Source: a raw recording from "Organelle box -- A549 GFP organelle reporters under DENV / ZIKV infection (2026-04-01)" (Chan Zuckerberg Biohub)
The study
Live A549 human lung adenocarcinoma cells, each well carrying one GFP-tagged organelle marker (SEC61B, TOMM20, EEA1 or CLTA), were imaged in 3D on a spinning-disk confocal every 6 h, uninfected or infected with Dengue or Zika virus, in two replicate wells each.

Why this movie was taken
It is one of 18 Dengue fields with the CLTA marker (wells D3, D4; this is D3), collected for comparison with Zika and uninfected wells; it was not chosen for what it shows. Left: GFP-CLTA, marking clathrin-coated vesicles, as a maximum projection that may not span the full cell depth. Right: label-free phase of the same field, one plane, reconstructed from brightfield. Only 4 frames, at 0, 6, 12 and 18 h after the first; filming began a few hours after virus was added, exact delay and dose not given. 0.352 µm per pixel. GFP is reduced in size, at fixed contrast with gamma 0.7; the brightest parts can saturate. Bleaching, drift and focus are uncorrected. No channel reports which cells are infected, and cells can move, divide or detach unseen between frames.

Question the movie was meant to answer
Do the distribution and brightness of GFP-CLTA, and the shape and number of cells, change over 18 h in a Dengue-infected well, and does any change differ from uninfected wells?

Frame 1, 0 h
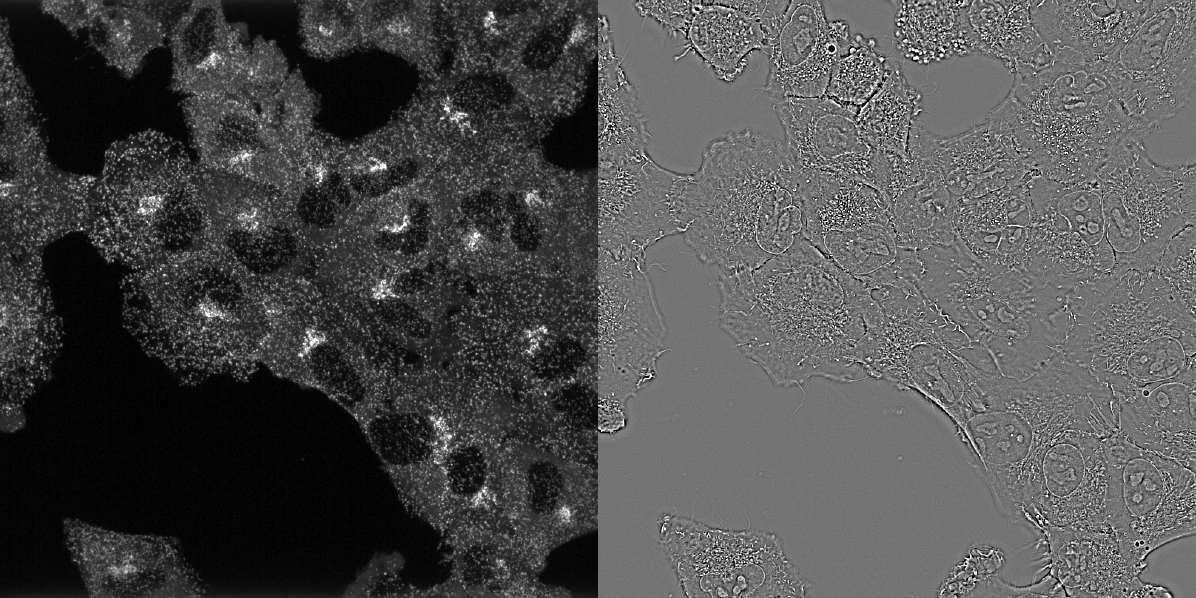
These A549 cells run clathrin traffic at two main sites, and GFP-tagged clathrin light chain A reports both. Triskelia, each built of three heavy and three light chains, assemble on the plasma membrane to pull in receptor cargo, and on trans-Golgi and endosomal membranes to sort cargo, then are stripped off and reused. The scattered puncta are probably mostly coated pits and vesicles. Those lying over the dark nuclei fit pits on the membrane above or below, merged by the projection. The dense cluster beside most nuclei is probably clathrin at the trans-Golgi and nearby endosomes, and the haze that the nuclei exclude is likely unassembled clathrin.

In other cells, Dengue commonly enters by clathrin-mediated endocytosis, replicates on ER membranes and matures through the trans-Golgi, so infection could disturb either pool. Entry may already be largely over, since virus was added hours earlier.

For now the cells look healthy: they form a spread, subconfluent sheet with thin lamellae at its free edges, and phase shows intact nuclei with nucleoli. A few cells near the top are compact and granular, which could be stress, crowding or normal variation. Nothing here identifies infected cells, so this is an early post-exposure reference, not an uninfected baseline.

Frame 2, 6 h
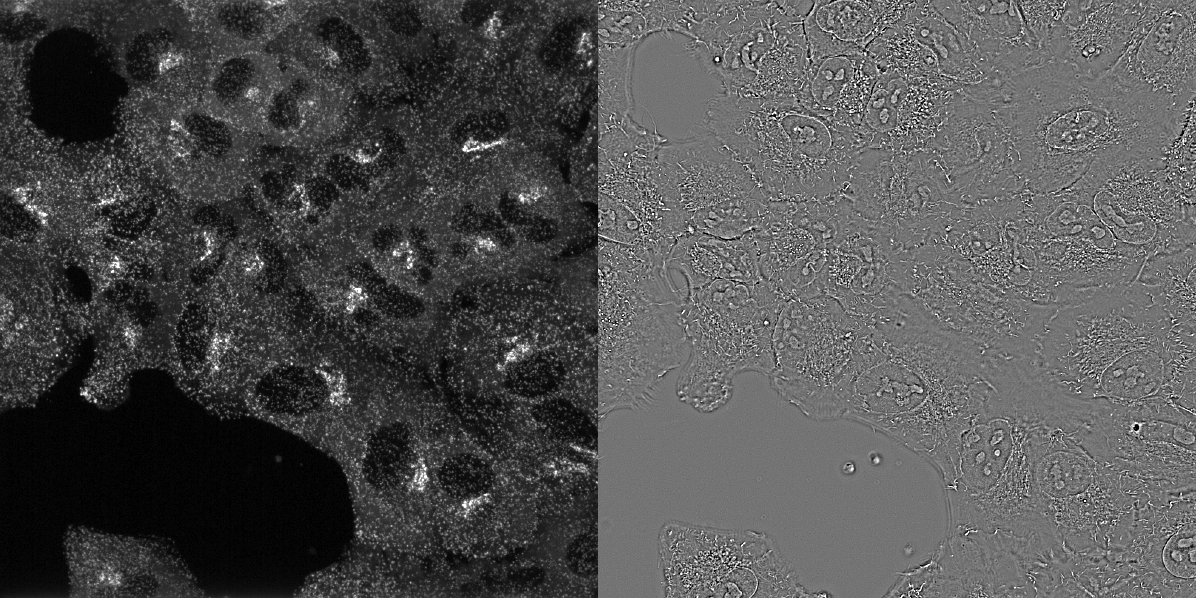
The A549 sheet has closed most of its gaps: the upper openings are now covered apart from one oval hole, and cells have advanced into the large lower gap behind smooth, thin margins. The isolated cell below has barely moved, so stage drift is not the explanation. A549 cells usually take about a day to double, so spreading and migration probably did most of this, with division or arrivals from outside the field adding to the visibly greater number of nuclei. Spread cells with clear nucleoli now occupy the area of the compact, granular cells, which may have flattened, moved or detached; widespread stress there now looks less likely.

Clathrin keeps its two-site organisation. Nearly every cell retains a juxtanuclear cluster, some drawn into arcs or bars along the nucleus, within normal Golgi variation. Peripheral puncta look somewhat finer and dimmer in places, but flatter cells, focus or bleaching could explain that. No Dengue effect is evident, though early infection could be silent here.

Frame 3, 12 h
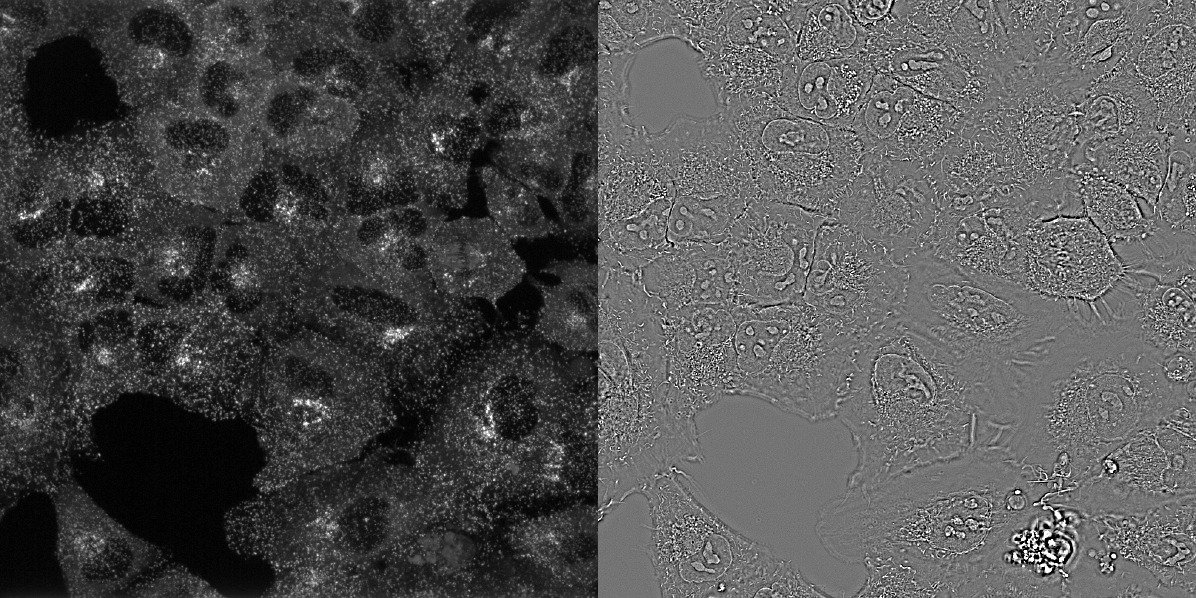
The A549 sheet is now closing, dividing and opening at once. Cells around the large lower gap have advanced again, and the formerly isolated cell is stretched and appears to meet the sheet, roughly halving the open area there; the upper oval hole has hardly closed. On the right, though, neighbours that were continuous have pulled apart around a compact, sharp-edged cell that is probably in metaphase. Its GFP-CLTA forms two striated fans on either side of a dark plate, with no juxtanuclear cluster: clathrin is known to sit on the spindle, where it helps crosslink kinetochore fibres (PMC7875487). Thin fibres still tether it to the substrate, as when cells dismantle focal adhesions to round up for division (PMC9106588), so mitotic rounding probably opened at least part of this gap.

Lower down, a clump of refractile, bleb-like bodies sits among spread cells, likely the remains of a dying cell, its GFP smooth and without puncta. Dengue can kill cells, but one clump also fits ordinary culture loss.

Elsewhere clathrin keeps its puncta and juxtanuclear clusters, though many clusters look softer and dimmer. Some arcs stay crisp, so Golgi loosening in some cells is possible, but uninfected fields also lose some cluster brightness over this interval, which favours a shared cause such as bleaching, focus or crowding.

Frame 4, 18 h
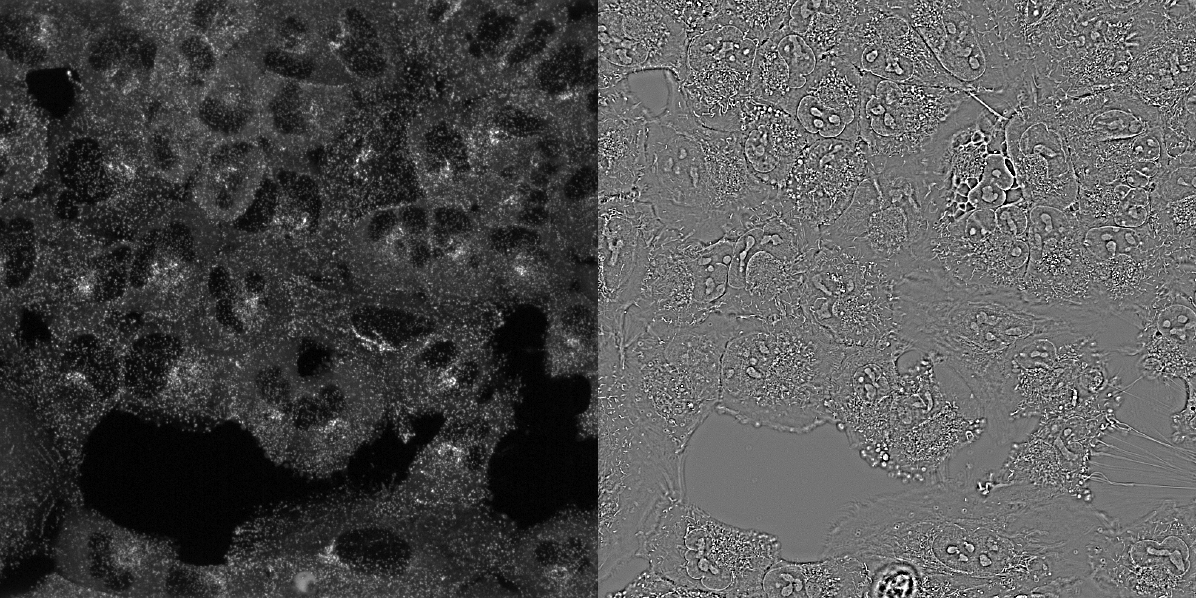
The A549 sheet has stopped gaining ground: the upper hole has nearly closed, but local retraction cancels that gain. The right-hand slits have merged into one gap of about 1,800 µm². Where a broad cell lay, two compact cells now pull on long retraction fibres. Another compact pair, with beaded, probably blebbing margins, occupies a single spread cell's place beside the lower gap. Division followed by incomplete respreading could explain both, as could contraction or virus-induced stress. The metaphase cell has probably divided, since two nuclei, each with a clathrin cluster, now lie near its place.

One cell higher up has become strikingly vacuolated: lucent compartments about 2-6 µm across crowd its cytoplasm and press on its lobed or paired nuclei. Zika infection is known to swell the ER into such vacuoles (PMC6971992), so a Dengue effect is plausible but unproven. The earlier clump has gone from its place. A separate refractile, rounded body near the lower edge, with bright, smooth GFP, could be its remnant or another detaching cell.

Clathrin keeps its puncta and many juxtanuclear clusters, one drawn into a crisp line along its nucleus. The brightest clusters have faded slightly while the overall GFP level has held. Uninfected fields fade similarly, but three of them show no comparable vacuolated cell at 18 h, while two other Dengue fields do.

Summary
A549 cells build clathrin coats at the plasma membrane to take in cargo and around the trans-Golgi and endosomes to sort it. GFP-CLTA shows both probable pools throughout, as scattered puncta and juxtanuclear clusters.

At 0 h the cells form a spread, gapped sheet. By 6 h they have closed most upper openings and advanced into the large lower gap, probably mainly by spreading and migration, with more nuclei in view. At 12 h the sheet is still filling the lower gap, but neighbours on the right have separated around a compact cell probably in metaphase, and a blebbed clump nearby is likely a dying cell. By 18 h net closure has stalled: the upper hole has nearly closed, but the right-hand gap has widened beside compact cells on retraction fibres. Two nuclei near the former mitotic cell may be its daughters, one cell is heavily vacuolated, and the clump is gone while a rounded, refractile body lies elsewhere. Many clusters look softer and dimmer at 12 and 18 h, yet a few stay crisp.

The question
Clathrin's two-site distribution persists in all four frames. The brightest GFP falls by about a quarter over 18 h and the field median by about a tenth; three uninfected fields lose about a fifth of their brightest signal too, so the softer clusters are not evidence of a Dengue effect. Visible nuclei increase most clearly from 0 to 6 h, although cells can enter the field. The open area falls from about 14,000 to 5,300 µm² by 12 h, then stays near 5,600; the three uninfected fields keep closing to 18 h, though two other Dengue fields do too. Compact cells with retraction fibres also appear without virus. The clearest candidate difference is vacuolation: at 18 h it appears in this and two other Dengue fields, spanning both wells, but in none of the three uninfected fields. These are few fields, and infected cells cannot be identified.

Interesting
1. Probable spindle clathrin: at 12 h, a compact cell carries two striated GFP-CLTA fans around a dark plate. In other cells clathrin helps crosslink kinetochore fibres (PMC7875487), so this probably shows clathrin redeployed in metaphase. I am fairly confident; DNA and tubulin labels with imaging every few minutes would test it.

2. A vacuolated cell: at 18 h, lucent compartments about 2-6 µm across press on lobed or paired nuclei, where a flat cell lay at 12 h. Zika is known to swell the ER into vacuoles before paraptosis-like death (PMC6971992); Dengue might do the same here, but endosomal swelling or general stress could also explain it. The vacuoles are clear, their origin is not; the SEC61B and EEA1 wells, with NS3 staining, would test it.

3. Compact pairs: at 18 h, cells on long retraction fibres and a pair with beaded margins occupy places where broad cells lay. Slow respreading after division, excess contractility or virus-induced adhesion loss are all possible. The shape change is clear but its cause is not; frequent imaging with an infection reporter, then ROCK inhibition, would help separate them.

